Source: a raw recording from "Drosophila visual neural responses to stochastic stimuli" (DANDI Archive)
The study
The authors manipulate ion channel expression in single cell types of the fly motion-detection circuit and ask how the timing of excitatory and inhibitory inputs sets the speed tuning of motion detection. T4 cells (light edges) receive excitation from Mi1 and Tm3 and inhibition from Mi4 and CT1.

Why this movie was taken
It is one of many recordings collected to measure the visual responses of individual cell types in control and manipulated flies. This one is a control female (Tm3_GC6f, no manipulation listed). Two-photon imaging (930 nm) of Tm3 neurons in the optic lobe of a living fly; GCaMP6f brightens as calcium rises. One grayscale fluorescence panel. The clip is an excerpt (raw frames 3917-4696 of 11369), 4 raw frames averaged per movie frame: 195 frames, about 0.31 s apart, 0 to 59.69 s, assuming 13 Hz (the series header says 3 Hz, taken as an error). Visual stimuli were used in the session, but what was shown during this clip and when is not stored. Horizontal stripes or uniform flicker are probably stray stimulus light. Frames appear already motion-corrected, so black margins and jumps may occur; 1 px smoothing, fixed contrast, no bleaching correction. Scale not recorded; orientation may be rotated or mirrored. The clip was not chosen for its content and may be uneventful.

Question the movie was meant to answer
Does Tm3 calcium fluorescence change over time in a control fly during a visual stimulus session, and if so where and with what time course?

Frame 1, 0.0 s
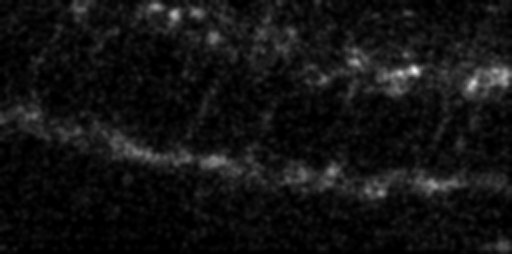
Tm3 neurons are columnar cells of the fly's ON motion pathway. From other work, they take input in the outer medulla largely from the lamina neuron L1, whose glutamatergic signal is sign-inverted, so Tm3 depolarizes when light increases. Each axon then runs inward to layers M9–M10, where it releases acetylcholine onto T4 dendrites, and continues to the lobula. Together with Mi1, Tm3 supplies T4's fast excitation, to be compared in time with inhibition from Mi4 and CT1, so the timing of Tm3's calcium signal matters for speed tuning. This control recording asks what that signal does when ion channels are left unaltered.

GCaMP6f outlines two arbor layers joined by faint, roughly parallel neurites, which fits columnar axons crossing the medulla. The thin, nearly continuous band is probably the M9–M10 terminals, and the patchier layer opposite it the more distal arbors, though orientation is not recorded and the assignment is tentative. A few distal clumps are brighter than their neighbours. One frame cannot tell whether those columns hold more calcium or simply more indicator or more in-focus membrane. Overall the signal is modest, so the cells may be near baseline, but only later frames can establish that.

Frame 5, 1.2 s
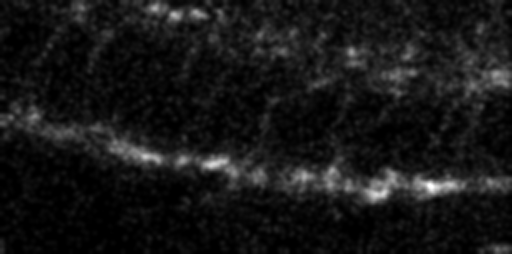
The Tm3 terminals in the presumed M9–M10 band are probably starting to gain calcium. After a brief dip at 0.3 s the band brightens along its whole length and has nearly doubled by 1.2 s in the strongest group, less toward the opposite end. If this is calcium, depolarization is opening voltage-gated calcium channels at these presynaptic sites, which would increase acetylcholine release onto T4. The compact distal clumps farther along the other layer also end brighter than at the start, so both layers take part.

One set of distal arbors, along the inner margin of that layer above the brightest terminals, does the opposite: it is still strong at 0.6 s and fades by 1.2 s. Separate calcium regulation, a second labelled cell type or a small shift of the focal plane could each produce this. The axons are too faint in single frames for their changing visibility to decide between them.

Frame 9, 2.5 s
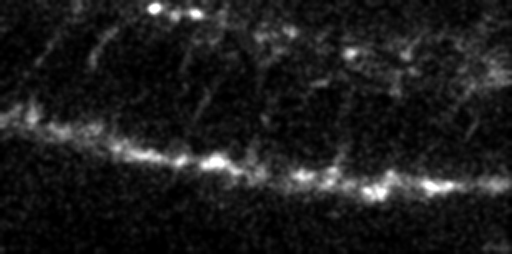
Tm3 cells in many columns probably keep gaining calcium. The terminals hold most of their early rise to 1.8 s and dip at 2.2 s, yet stay well above their opening level. At 2.5 s nearly the whole band brightens in one step, to about twice its opening brightness or more, and the compact distal clumps and several axons brighten with it.

Such synchrony across columns and layers is what a shared ON input through L1 would produce: each cell depolarizes, and calcium channels open in its arbors and terminals. GCaMP6f can rise within one 0.3 s step, so dips and steps of this size could be real, although small movements can also make the whole plane flicker. The tissue outside the arbors stays dark, which argues against stray stimulus light.

The arbors along the inner margin of the distal layer keep fading to about 2 s and recover only slightly at 2.5 s. They therefore do not share the rise.

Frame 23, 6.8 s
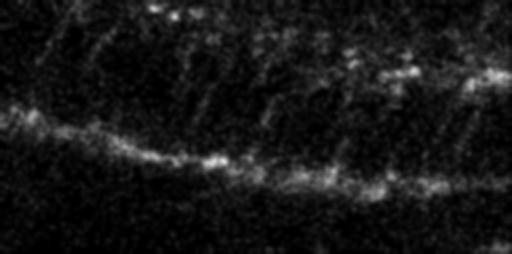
The Tm3 terminals stay in a high state for several seconds and then lose it. They fluctuate, dipping at 3.1 and 4.9 s and peaking at 4.0 and 5.8 s, but even at the dips they remain well above their opening level. The 4.0 s peak is about three times the opening signal. Between 5.8 and 6.8 s the whole band falls, most in the strongest group. Sustained or repeated ON drive through L1 could keep calcium channels open this long, and its end would let pumps clear the terminals. With no stimulus record, the fall cannot be matched to light.

The arbors along the inner margin of the distal layer recover first, brightening from 5.5 s and strong again by 5.8–6.2 s, while the terminals are still high. The far-end clumps fade with the terminals. A single tilt of focus should change both layers together, so this lead favours separate control or a different labelled cell, without excluding movement.

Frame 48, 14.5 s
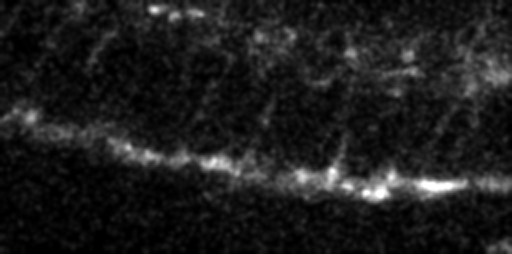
The Tm3 terminals pass through a quiet spell and then return to a high state. The band keeps falling to about 8 s, stays low and even through 10.5 s and begins to rise at 10.8–11.1 s. It slips back at 11.7 s, then climbs in uneven steps to 14.5 s. The whole band gains, most steeply the terminals that led the earlier rise, which reach nearly three times their quiet level. A ramp over seconds is slower than GCaMP6f's onset, so if this is calcium, depolarization probably built up or was repeated, with more acetylcholine release onto T4. This onset follows the first one by about 10 s.

The arbors along the inner margin of the distal layer do the reverse: they are strong through the quiet spell, lose about a third of their signal between 11.4 and 11.7 s, and are only partly recovered by 14.5 s. They dim in place, with the same outline, which fits a local loss of signal better than tissue leaving the plane. A small focal shift remains possible.

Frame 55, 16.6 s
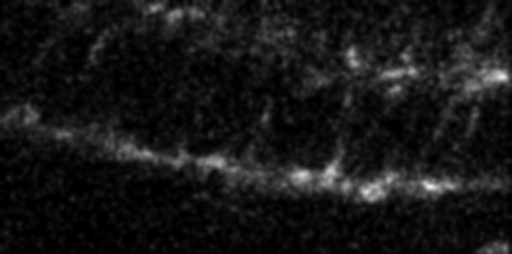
The Tm3 terminals hold their high signal for almost two seconds more and then lose it. The terminal that was among the brightest weakens first, at 16.3 s, while the group beside it briefly brightens; by 16.6 s the whole group is falling. GCaMP6f usually decays within a second, so a single brief calcium transient would not explain this plateau. If the signal is calcium, ON drive was probably sustained or repeated, and the fall would mean that channels closed and calcium was cleared, reducing acetylcholine release onto T4. The fall comes about 10 s after the one near 6.7 s.

The arbors along the inner margin of the distal layer regain signal by 16.0 s, before the terminals drop, and the far-end clumps fade with the terminals. This is the order seen at 5.8–6.8 s. One tilt of the focal plane does not easily give a lead of half a second or more, so separate control or a different labelled cell deserves equal weight.

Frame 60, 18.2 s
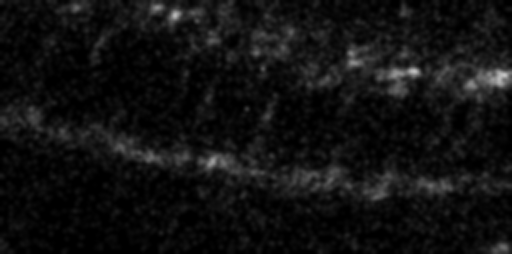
The Tm3 terminals finish losing their signal, and by 18.2 s the group that had been brightest is faint and nearly even, its separate boutons hard to pick out. Most of the drop is over within about 0.6 s and the rest trails off over the next second, steepest in this group and less toward the other end of the band. An abrupt end of ON drive, followed by clearance of calcium and GCaMP6f's own decay, would give this shape. Acetylcholine release onto T4 would fall with it.

The arbors along the inner margin of the distal layer stay bright, so bleaching or a general loss of fluorescence cannot explain the fall. An axon joined to one terminal dims along with it, as expected if the whole cell is losing calcium. Of the three far-end distal clumps, two fade with the terminals while the middle one keeps its signal; neighbouring structures therefore do not all follow the same time course.

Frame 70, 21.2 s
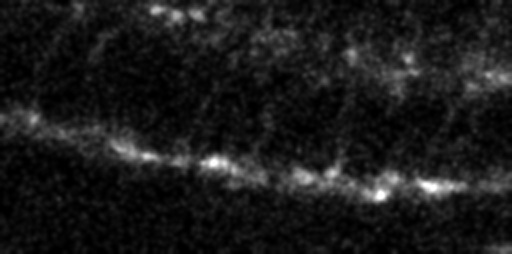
Tm3 terminals in many columns probably gain calcium together at the end of this interval. The band stays low with only small fluctuations from 18.2 to 20.6 s, then brightens along most of its length by 21.2 s. The strongest group more than doubles and its boutons stand out again. A step within about 0.6 s suits GCaMP6f onset better than the slow climb before 14.5 s. Broad ON input through L1 could depolarize these columns and open presynaptic calcium channels, raising acetylcholine release onto T4. Like the two rises before it, this one starts about 10 s after its predecessor, which suggests a timed drive.

The arbors along the inner margin of the distal layer drop within the same 0.6 s, while the far-end clumps brighten. The exchange between layers has now come with three onsets. A local loss of signal or a stimulus-linked movement could cause it.

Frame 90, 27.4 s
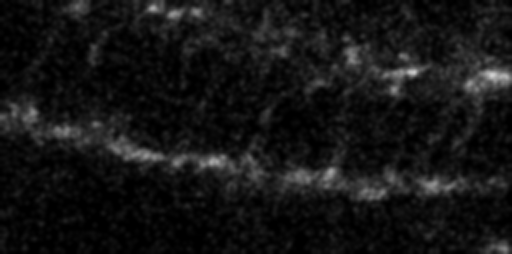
Tm3 terminals hold the high state that began at 21 s for about five seconds, then lose it. They sag to about 22.8 s, reach their highest level at 23.1–24.3 s, dip near 25 s and recover at 25.8 s. From 26.8 s the whole band falls, and it is dim by 27.4 s. If this is calcium, ON drive through L1 was probably sustained or repeated, since one brief event reported by GCaMP6f would not last this long. The far-end distal clumps share the 23.4 s rise and fade earlier, by about 25 s. Axons that are faint in quiet periods show longer stretches at 23.4–24.3 s, lying where they lie when dim, which fits calcium rising along the axon.

The arbors along the inner margin of the distal layer stay dim until 25.5 s and are strong again by 26.2 s, half a second or more before the terminals fall. As the diffuse signal just distal to them fades, they look crisper. A change of focus is therefore not needed to explain their sharper outline, though it is not excluded.

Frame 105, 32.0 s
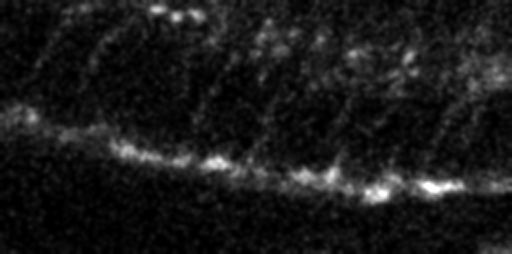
Tm3 cells in many columns probably take up calcium together again at 32.0 s, after about three quiet seconds. The terminals dim further to about 29 s, stay low through 30.5 s, recover slightly from 30.8 s, then brighten sharply along most of the band at 32.0 s, most in the group that led earlier rises and less at the opposite end. Such a step suits broad ON depolarization through L1, opening presynaptic calcium channels and raising acetylcholine release onto T4. The far-end distal clumps brighten with it, and longer axon stretches appear in several columns.

The arbors along the inner margin of the distal layer fade mainly between 30.8 and 31.4 s, before most of the terminal rise. Together with their early recovery near 26 s, this gives the two layers different timing, which one focal tilt explains poorly. The terminals now rise near 1, 11, 21 and 31–32 s and fall near 6.7, 16.8 and 26.8 s, a period of about 10 s. A repeating stimulus is the simplest cause.

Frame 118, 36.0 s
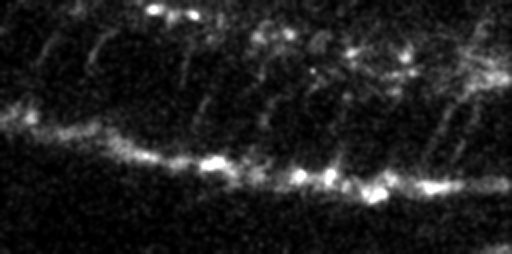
The Tm3 terminals stay high for about four seconds, dip together and rebound strongly at 36.0 s. After a flicker at 32.3 s they peak at 32.9 s and remain bright through 34.8 s, so ON drive through L1 was probably sustained or repeated. Nearly the whole band is then dimmer at 35.1–35.4 s, still well above its quiet level, and brightens within 0.9 s to one of the strongest states so far. A short change in drive could do this, but the far-end clumps, axons and even the inner arbors brighten in the same frame, so a brief movement that sharpened the whole plane may add to it. The tissue beyond the terminals stays dark, which argues against stray light.

The arbors along the inner margin of the distal layer return at 36.0 s, about 4.8 s after they faded and while the terminals are still high. That is their usual place in the cycle, so the brief brightness of both layers reflects their different timing.

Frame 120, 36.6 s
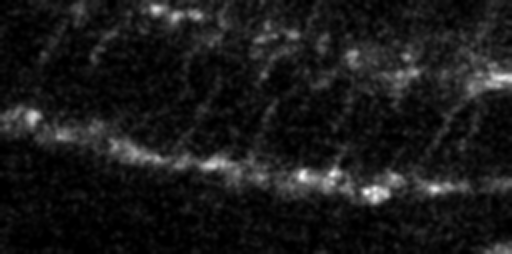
Tm3 terminals begin to leave their high state. Boutons in many columns dim together, mostly in the first 0.3 s and less afterwards, and the compact distal clumps fade with them. If this is calcium, ON drive through L1 probably stopped, channels closed and pumps began clearing the arbors and terminals, lowering acetylcholine release onto T4. Part of the first step may be the end of the short whole-plane brightening at 36.0 s. The end of the band away from the strongest group changes much less, so the fall is not a uniform loss of fluorescence.

The arbors along the inner margin of the distal layer hold the signal they regained at 36.0 s. One of them turns from a broad haze into a crisp, bright process because the diffuse signal just distal to it fades with the terminals, so its sharper outline need not mean a change of focus. With the inner arbors back and the terminals falling, this looks like the end of a high phase, about 10 s after the fall near 26.8 s.

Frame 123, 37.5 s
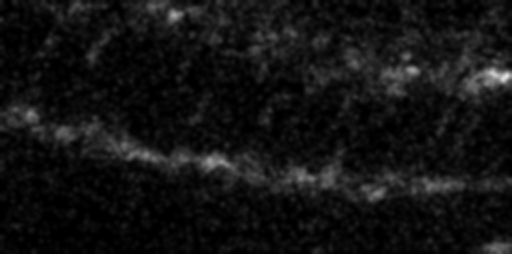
Tm3 terminals continue to lose signal as their high phase ends. The strongest boutons dim at each step from 36.6 to 37.5 s and lose their sharp outlines, terminals toward the opposite end now weaken too, and the far-end distal clumps fade, mostly after 36.9 s. The strongest group has lost most of its elevated signal by 37.5 s. If calcium is falling, ON drive through L1 probably remained low while pumps and exchangers cleared it, reducing acetylcholine release onto T4; GCaMP6f's tail would stretch the decline.

The arbors along the inner margin of the distal layer stay bright throughout, so fluorescence is not lost uniformly. Several axons fade at the same time as the terminals. That is expected if calcium falls along the whole cell, although movement may blur single frames as well.

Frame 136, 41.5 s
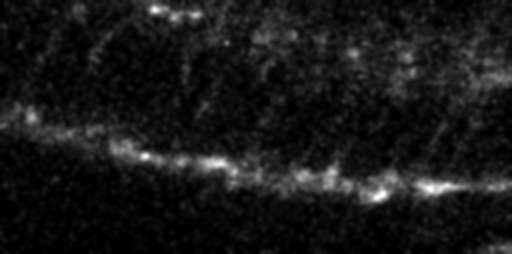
Tm3 cells in many columns probably take up calcium together again, after about three quiet seconds. The terminals settle a little lower by 38.5 s and stay low through 40.3 s. They brighten along most of the band at 40.9 s and again at 41.5 s, when the gain is concentrated in the strongest group and the opposite end adds little. The far-end distal clumps rise over the same steps. Broad ON depolarization through L1 would open calcium channels in these compartments and increase acetylcholine release onto T4.

The arbors along the inner margin of the distal layer hold their signal until 40.9 s and lose over a third of it in one step at 41.2 s. The exchange between layers has therefore returned, with both layers switching within half a second of each other.

This onset comes about 10 s after the one near 31–32 s, so the 10 s rhythm continues, as a repeating stimulus would produce. A movement tied to that stimulus could contribute to the exchange.

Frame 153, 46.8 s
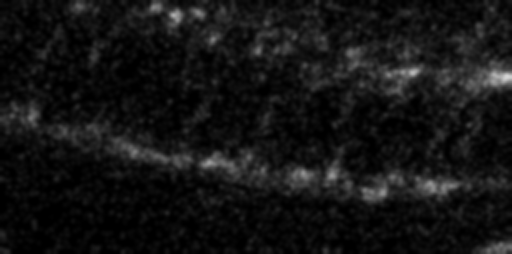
The Tm3 terminals hold a high but fluctuating signal for about five seconds and then lose it. Boutons ease off to 43.1 s, brighten again in many columns at 44.3 s together with the far-end distal clumps, dip at 44.9 s and rebound across the band at 45.2 s. The strongest group stays high to 46.2 s while the rest of the band is already fading. By 46.8 s the whole band is dimmer. One brief event reported by GCaMP6f would not last this long, so if this is calcium, ON drive through L1 was probably sustained or repeated, then ended as pumps cleared the terminals and acetylcholine release onto T4 dropped.

The arbors along the inner margin of the distal layer are already recovering at 45.5–45.8 s, while the terminals are still strong, and are bright by 46.5 s. The far-end clumps weaken from 45.8 s. As in earlier cycles, the inner arbors lead the terminal fall by half a second or more, which a focal tilt alone does not predict.

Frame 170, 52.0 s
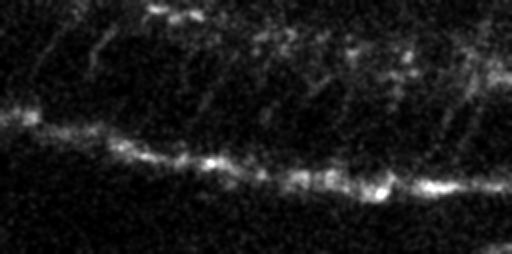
Tm3 cells in many columns probably take up calcium together at the end of this interval, after about four quiet seconds. The terminals sink to their low by 49–50 s, as expected if ON drive stayed low while pumps cleared calcium. They rise from 51.1 s, step up at 51.4 s and again at 52.0 s, with the largest gain in the strongest group. Broad depolarization through L1 would open presynaptic calcium channels and raise acetylcholine release onto T4. One far-end distal clump starts to rise by 50.8–51.1 s and another at 51.4 s, while the middle one falls back; axons become clearer in columns at both ends. The quiet level matches that of earlier quiet spells, so bleaching has not caused them.

The arbors along the inner margin of the distal layer are strong to 50.5 s, weaken by 51.1 s and reach a low at 51.7 s. Their loss again starts slightly before the terminal rise. This onset follows the last by about 10 s, which keeps the rhythm regular.

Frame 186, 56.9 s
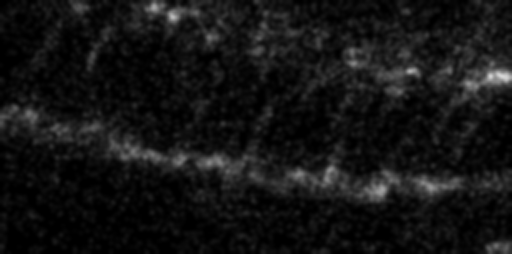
Tm3 terminals hold a high but fluctuating signal for about five seconds, then lose it across the columns. Boutons stay strong from 52.0 to 54.8 s with a peak at 54.2 s, dip at 55.1–55.7 s, recover mainly in the strongest group at 56.0–56.3 s and are dim along the whole band by 56.9 s. If this is calcium, ON drive through L1 was probably sustained or repeated, then ended as pumps cleared the terminals and acetylcholine release onto T4 dropped.

The arbors along the inner margin of the distal layer brighten from 56.0 s, while the strongest terminals are still high, and are strong by 56.6–56.9 s. Terminal falls have now come near 6.7, 16.8, 26.8, 36.9, 46.5 and 56.8 s, close to 10 s apart each time. Such regularity favours a timed stimulus. Stimulus-evoked movement could add to the exchange between layers, but the inner arbors' repeated lead over the terminals makes movement an incomplete account.

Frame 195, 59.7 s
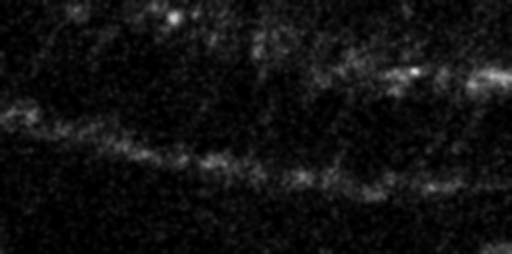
The Tm3 cells settle into another quiet phase. Boutons in the strongest group keep dimming from 56.9 to about 58.5 s, the rest of the band loses less, and through 59.7 s the terminals only fluctuate at a low level. If this is calcium, ON drive through L1 probably stayed low while pumps and exchangers cleared the remainder, and GCaMP6f's tail adds to the slow finish. Acetylcholine release onto T4 would then be low.

The arbors along the inner margin of the distal layer stay bright despite some flicker, as in earlier quiet phases, so neither bleaching nor a uniform loss of fluorescence explains the dim terminals. Axon stretches seen at 56.9–57.2 s become faint, as they do in each quiet phase.

Across the clip, terminal signal stays high for about five seconds, then low for a similar time, six times at a 10 s period. A calcium response to a timed stimulus is the likeliest source of the terminal swings. Without the stimulus record and a motion control, their exact size as calcium remains uncertain.

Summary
Tm3 neurons carry light-increase signals through the medulla. From other work, L1 drives them largely through a sign-inverting glutamatergic synapse (PMC6845231), and their terminals probably excite T4 with acetylcholine (PMC5435463). GCaMP6f here reports calcium in presumed distal arbors and M9–M10 terminals, joined by thin axons.

The terminals alternated between high and low signal six times. They rose near 1, 11, 21, 31–32, 41 and 51 s and fell near 6.7, 16.8, 26.8, 36.9, 46.5 and 56.8 s, a period of about 10 s. The brightest moment was at 4.0 s. Many columns changed together, by unequal amounts: the strongest group nearly tripled, the far end rose by about two thirds. Axons and most compact distal clumps followed the terminals. Arbors along the inner margin of the distal layer did the reverse, losing about a quarter to a third of their signal in each high phase.

Repeated, sustained ON drive that opens calcium channels, followed by calcium clearance, is the simplest account of the terminal cycle. Axons brightened without visibly changing place, which argues against a large focal shift; a small one remains possible. Acetylcholine release and T4 activity were not measured.

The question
Yes for fluorescence, probably for calcium. Tm3 signal changes over time, mainly in the terminal band and most in one group of columns. High phases last about five to six seconds and recur every 10 s; rises take from about 0.6 s (21.2 s) to over 3 s (11–14.5 s), while most of each fall takes about a second. The quiet level is nearly the same from 8 s to 59.7 s, so bleaching is negligible.

A second control fly's Tm3 terminals and distal arbors alternate at a similar 10 s period, whereas a third shows a less regular pattern. A timed stimulus therefore probably drives the cycle, but without the stimulus record the responses cannot be tied to light.

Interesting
The inner-margin arbors dim when the terminals brighten, keep their outline, and recover about 0.7–1.1 s before the terminals fall (5.6 versus 6.7 s, 35.9 versus 36.9 s). One focal tilt should move both layers at once, so a separately controlled compartment or another labelled, OFF-responding cell type is at least as likely. In other work Tm3 calcium rises to light in all its medulla layers (PMC6845231), and in the second control fly the distal layer rose with the terminals, so this is not a general Tm3 trait. Confidence in any one cause is low. A calcium-insensitive red marker, volume imaging and sparse labelling would test it.

High phases outlast one brief GCaMP6f response. Other work finds transient Tm3 responses to 5 s light flashes (PMC6845231), so a moving or flickering stimulus may renew the drive. Confidence is moderate to low. Comparing steps with gratings under synchronized recording would test it.

Within high phases the terminals dip and rebound, often late (35.1–36.0, 44.9–45.2, 55.7–56.3 s). These fluctuations do not repeat at a fixed point in the cycle, and they are partly shared by unrelated structures, so irregular drive, noise and small movements are all possible. Aligning many trials to stimulus times, with motion traces, would separate these.

